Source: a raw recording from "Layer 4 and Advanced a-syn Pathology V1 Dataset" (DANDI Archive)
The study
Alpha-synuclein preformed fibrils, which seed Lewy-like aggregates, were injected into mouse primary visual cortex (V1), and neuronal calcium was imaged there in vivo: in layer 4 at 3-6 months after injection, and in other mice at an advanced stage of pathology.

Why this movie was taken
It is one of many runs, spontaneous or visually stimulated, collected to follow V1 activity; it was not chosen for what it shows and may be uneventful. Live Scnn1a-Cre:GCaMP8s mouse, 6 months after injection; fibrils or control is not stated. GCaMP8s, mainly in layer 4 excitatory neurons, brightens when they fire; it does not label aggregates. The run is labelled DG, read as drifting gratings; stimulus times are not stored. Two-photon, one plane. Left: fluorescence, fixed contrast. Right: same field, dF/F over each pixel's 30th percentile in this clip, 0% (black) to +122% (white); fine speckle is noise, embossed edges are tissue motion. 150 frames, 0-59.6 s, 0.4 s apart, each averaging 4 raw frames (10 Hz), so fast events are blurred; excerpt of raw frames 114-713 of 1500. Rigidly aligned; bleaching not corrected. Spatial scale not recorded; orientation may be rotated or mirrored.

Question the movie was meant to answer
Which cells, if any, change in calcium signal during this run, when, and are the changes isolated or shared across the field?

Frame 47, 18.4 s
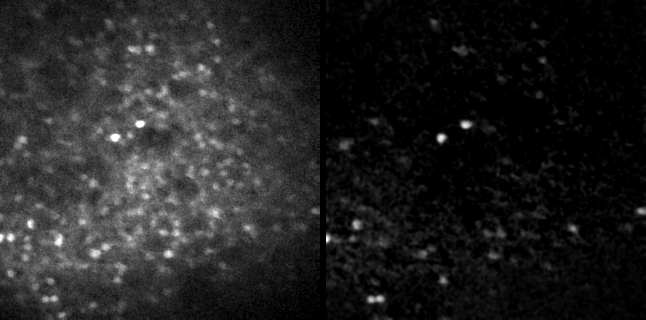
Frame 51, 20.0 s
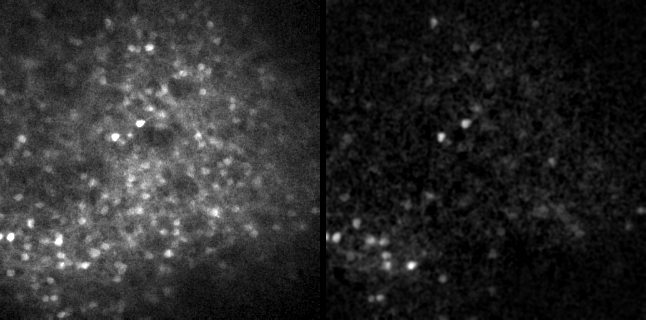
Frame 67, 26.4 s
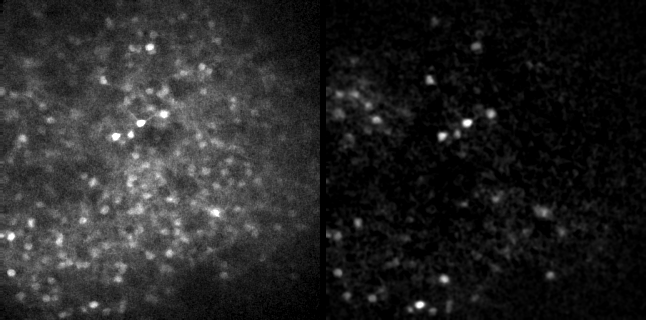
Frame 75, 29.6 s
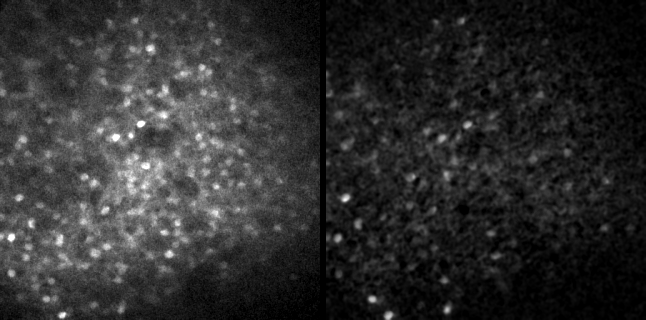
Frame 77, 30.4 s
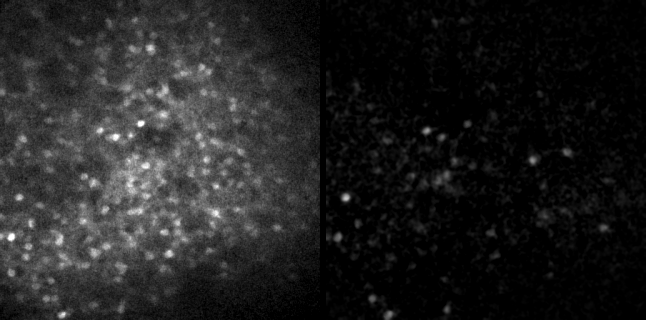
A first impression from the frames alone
Local groups switch on just after the shared wave collapses, like an OFF or release-from-suppression response. Seen: the lower-left group starts at 18.8 s after the 18.4 s fall, below-gap somata at 43.2 s after the 42.4 s fall, the lower-central group at 51.2 s after the 50.4 s fall, and a weak lower-left group at 59.2 s after the 58.4 s fall. Inference: repeated starts within about a second of a field-wide fall suggest the fall itself may trigger them, through OFF input, rebound, or loss of surround suppression. The notes call this added local drive and do not consider locking to the fall. Motion near 18.4, 43.2 and 48-53 s is a serious caveat.

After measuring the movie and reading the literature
No link shown between bursts and brightness falls
Two small groups of mouse visual-cortex cells did light up just after a shared drop in brightness, but across 15 cycles of about four seconds such bursts were no commoner after the drop than at several other times, so an "off" or rebound response is not shown, although a weak one could have been missed.

The claim is that small groups of layer 4 neurons switch on because the shared signal falls, as an OFF, rebound or release-from-suppression response would do. Stimulus times and receptive fields are not available, so none of these mechanisms can be tested. The one test that could be run, whether burst starts follow falls, came out against the claim, but with low power.

The rhythm is real. The field brightens and dims every 4.0 s, in proportion to baseline over most of the field, so a constant light leak does not explain it. It leads in two of three other grating runs and in neither spontaneous run. That it is the grating cycle is inferred.

Two of the four cited events are real bursts. At 18.8 and 51.2 s, 24 of 297 cells rise together, strongest in the lower left and lower centre. None of the 9 lower-left starters was bright beforehand, and 5 of 9 were still above half peak at 22 s. The events at 43.2 and 59.2 s involve 6 cells each, below the median frame of 7.

The link to the fall is not supported. Bursts of at least 17 cells start after 5 of 15 falls, and in 5 of 15 cycles during the rise. Cell onsets 0.4-0.8 s after the fall are not in excess (p=0.43); nor are local patches (p=0.13-0.63), nor onsets in 0 of 5 other movies. The cells that start at 18.8 or 51.2 s rise after about 6-7% of other falls, as they do at other phases. Ten of 11 lower-central starters also rise in some rise phase.

Some results lean the other way. Onsets are rarest during the fall (p=0.003) and then recover; the 43.2 and 51.2 s cells are loosely clustered (p=0.05, 0.035); and six responding cells per fall would be detected in only 24 of 60 simulations. The shared signal is rising again by phase 3.2 s, so an early response to the next grating would look the same.

The processing matters. Four-frame averaging limits lags to 0.4 s steps; a 60 s excerpt gives only 15 falls; single-plane data cannot exclude focus shifts; and 8-bit scaling clips 0.1% of pixels. These could hide a weak locking, but are unlikely to create bursts in compact somata lasting seconds.

Delayed reactivation after a grating flash and clustered ON/OFF neurons are already described. No source paper was found. Injection is not stated, so nothing here bears on synuclein.

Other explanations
1. Genuine offset, OFF or rebound response in some cells on some falls. For: two bursts rank 6th of 150; 5 of 15 falls are followed by a burst. Against: the same fraction in the rise; left-out rates for the starting cells are ordinary (0.060, 0.071); 10 of 11 lower-central starters also rise in a rise phase. My earlier count (1.4-1.9 versus 0.8-0.9 of 15) was inflated by selection and is withdrawn as support. About 0.12.
2. Early response to the next stimulus. For: the shared signal already rises again at phase 3.2 s; starting cells also rise in rise phases. Against: cannot be tested without stimulus times, and 18.8 s is only 0.4 s after the fall frame. About 0.10.
3. Motion or focus. For: 0.5 px excursion at 18.0-18.4 s and poorest image match at 48-53 s. Against: compact somata stay bright for seconds after registration. Focus change in depth was not measured. About 0.05.
4. Subtraction artefact: a patch that falls less seems to rise. It contributes to the residual peak at phase 2.4 s (p=0.04), which loses significance when absolute rise is required. About 0.03 for the two bursts.

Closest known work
Nearest opened: PMC4537103 (passages): a grating flash gives delayed reactivation in V1, hundreds of ms later, lasting about 2 s. Same: late activity after a visual event. Differs: flash, layer 2/3, known stimulus times; here no locking is shown.
PMC9072422 (passages): ON and OFF neurons cluster in mouse V1, about 25% of data from layer 4. Same: local groups could prefer offset. Differs: they tested ON/OFF preference; here it cannot be.
PMC5519560 (passages): coherent grating-driven neuropil in mouse V1 layer 2/3. Same: shared, visually driven signal. Differs: layer; passages read show no post-offset local groups.
PMC7092962 (opened, no match for offset terms; abstract only otherwise): grating responses strengthen towards layer 4.
PMC8643497 (abstract only): cortical dysfunction after striatal synuclein seeding.
What is left as new: nothing, because the locking is not shown.

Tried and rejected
Residual patch score peak at phase 2.4 s (p=0.04): it falls during the drop and is not significant when patches must truly rise. Repeating stimulus order: pattern similarity only decays with lag (0.47 to about -0.3). Uniform light offset: drop scales with baseline. My first reading that some lower-left starters were already active before 18.4 s: 0 of 9 were, withdrawn. First script failed, rerun as a check. Motion frames removed: no post-fall excess appears.

